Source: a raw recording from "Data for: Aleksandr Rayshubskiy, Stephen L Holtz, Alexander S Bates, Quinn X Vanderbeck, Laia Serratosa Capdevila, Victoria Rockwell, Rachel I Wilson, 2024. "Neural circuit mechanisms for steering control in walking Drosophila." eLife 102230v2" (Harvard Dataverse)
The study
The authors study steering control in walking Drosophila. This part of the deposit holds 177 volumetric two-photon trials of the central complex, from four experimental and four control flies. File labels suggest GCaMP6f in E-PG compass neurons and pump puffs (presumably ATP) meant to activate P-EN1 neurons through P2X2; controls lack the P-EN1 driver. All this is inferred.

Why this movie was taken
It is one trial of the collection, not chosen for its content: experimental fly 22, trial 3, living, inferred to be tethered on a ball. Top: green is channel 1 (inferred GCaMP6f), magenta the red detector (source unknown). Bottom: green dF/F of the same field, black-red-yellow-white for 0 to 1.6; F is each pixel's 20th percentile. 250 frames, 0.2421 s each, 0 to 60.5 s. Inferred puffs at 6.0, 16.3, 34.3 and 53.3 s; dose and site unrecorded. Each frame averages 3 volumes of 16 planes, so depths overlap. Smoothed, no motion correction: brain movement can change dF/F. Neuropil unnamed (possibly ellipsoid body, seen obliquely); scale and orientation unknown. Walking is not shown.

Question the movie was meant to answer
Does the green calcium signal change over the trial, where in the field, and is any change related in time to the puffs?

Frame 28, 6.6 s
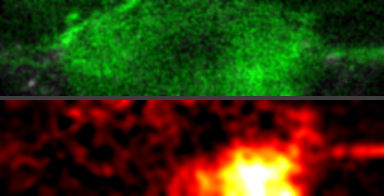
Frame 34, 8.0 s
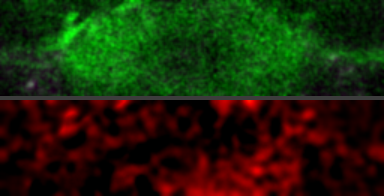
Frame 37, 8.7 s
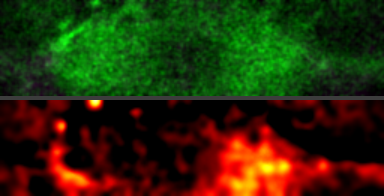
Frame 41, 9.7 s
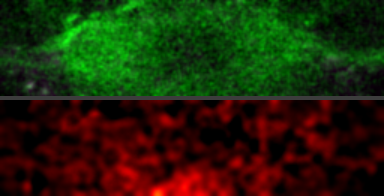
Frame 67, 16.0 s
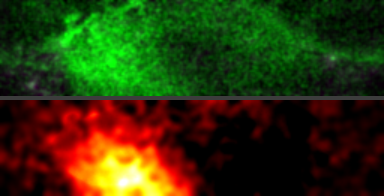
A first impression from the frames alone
After the three brief puff responses, E-PG activity reappears at or near its pre-puff position; after the largest response it does not. Seen: before puff 4 the bump lies in the lower middle and adjoining far lobe (53.5 s). It moves to the puff-responsive lobe (53.9 s), then lies along the lower neuropil again (55.2 s). Before puff 3 it sits high in the lobe (32.1 to 34.5 s), and after the low response activity again includes the middle and upper lobe (36.2, 37.9 s). Before puff 1 there is only a faint lower-middle patch (3.4 s), and a weak one is there again at 9.7 s. After puff 2, the strongest, the far-lobe bump of 16.0 s does not return; activity stays in the responsive lobe to 20.7 s. Inference: a stored heading may survive a modest displacement, through residual E-PG activity, sensory input, or a corrective turn by the fly, and be overwritten or left uncorrected after a large one. Established: flies can turn to restore a preferred heading, so a behavioural correction is a plausible route. The puff 1 case is weak, and four events allow coincidence.

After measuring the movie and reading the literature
Fly compass sometimes returns after a forced jump
After a chemical puff pushed the fly's internal compass signal to a new place, it went briefly back close to its starting place in one of four cases and part of the way in another; the study's own paper already reports that such returns happen in some trials and not others.

The test that would settle the cause, alignment with the fly's walking, cannot be run here, and the two tests that could be run gave no support to the first reader's inference.

E-PG neurons carry a bump of activity round the ellipsoid body that stands for heading. The paper's Methods confirm that ATP puffs on P-EN1 neurons push it. I registered the frames, cut the ring into 16 sectors and followed the bump. All 4 of 4 puffs in this trial send it to lower right (-37 to -59 deg).

What follows differs. After puff 4 the bump goes back close to its start: the lower sector falls to 0.64 and rises again to 1.36 at 55.2 s as the responsive lobe decays. It stays under a second, too short for the paper's own dwell rule, under which 0 of 4 puffs here count within 5.6 s. After puff 3 it stops 28 deg short. Puff 1 has too faint a bump beforehand to score. After puff 2, the strongest, it moves further away. So 1 of the 3 claimed returns is clear, 1 partial and 1 unscorable; the non-return is real.

Across 20 puffs in four movies (two flies), the bump came near its own starting position no more than near other puffs' (8 against 8.2, p 0.71), and response size did not predict return (rho 0.21, p 0.38). Spontaneous shifts came back at least as often: 40 of 76 windows, or 10 of 13 free of puff aftermath, against 5 of 14 puff jumps. The control movie also shows returns, 3 of 5 modest shifts, with no shift over 60 deg in 10 puffs. These samples are small and the windows overlap, so they do not show that corrections are absent, only that these movies cannot tell correction from wandering.

Could processing make this? Averaging 16 overlapping planes and cropping the lower ring blur the angle and weaken activity at the bottom, so partial returns and fades are uncertain to tens of degrees, and 0.24 s frames cannot resolve a fast route. The percentile baseline alone would not move the brightest sector from -56 to -101. Choosing this 60 s from 87 or so stimulations per fly makes four events a poor basis for a rule.

The paper already reports the phenomenon: return in many trials but not all, 40% of trials, with compensatory turns. It also gives 35% in the few control jumps. It credits earlier work by Green et al. 2019, which I could not open. I could not view Figure 4. What is left as new is only a size rule, which has a 3% chance.

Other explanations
1. Ordinary bump wandering explains this trial's apparent returns: about 50%. For: own against shuffled start gives 8 against 8.2; spontaneous shifts over 60 deg came back within 25 deg in 40 of 76 overlapping windows, and in 10 of 13 windows when puff aftermath is excluded, no less often than after puffs (5 of 14). Against: the 76 windows can include puff aftermath, the 13 overlap and are few, and they differ in bump brightness; the paper reports turns in the direction that restores the bump.
2. Corrective turn to an internal goal: about 35%. For: paper; puff 4 returns 1.7-1.9 s after the puff, compatible with turns 1.0-1.5 s after the jump. Against: no ball data here; puff 4's return fails the dwell rule.
3. Leftover E-PG activity at the old position: about 10%. For: at puff 4 the -101 sector never fell below 0.64 until 55.4 s. Against: it fell and rose again; puff 3's upper position was not regained.
4. Movement or depth blending: under 5%. Jumps and the puff 4 return survive registration, and frames 228-230 are not large-motion frames.
5. Overwriting by a large response: under 5%; no size relation found, low power.

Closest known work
Nearest, opened: PMC12279373 (source paper). Same preparation and same result, with walking and DNa02 recorded. Left as new: only the untested size rule, which my data do not support.
Green et al. 2019, Nat Neurosci: not opened and not returned by my searches; cited by the source as the earlier report of P-EN1 stimulation, bump jump and compensatory turn.
PMC10881393, opened in passages: +/-90 deg visual rotations move the E-PG bump, flies turn back, FC2 holds the goal; differs in using bar jumps.
PMC10881397, opened in passages: corrected and uncorrected cue jumps, P2X2/ATP on PFL2; differs in cells and readout.

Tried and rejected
Size rule: no significant relation, n = 20. Return to own start more than to others': no. Return by the paper's dwell rule within 5.6 s in this trial: 0 of 4. Puff 1 return: not scorable; note that the paper-style seventh-percentile fade rule would keep this event, and it still shows no return. Full puff 3 return: 28 deg short. Puff 4 as unmasking only: unlikely, the sector dips and rises. Ring-centre error. Positive control: the same measure finds returns within 2-7 deg in fly19_trial08 and fly19_trial09. Not runnable: alignment with walking; all 177 trials.

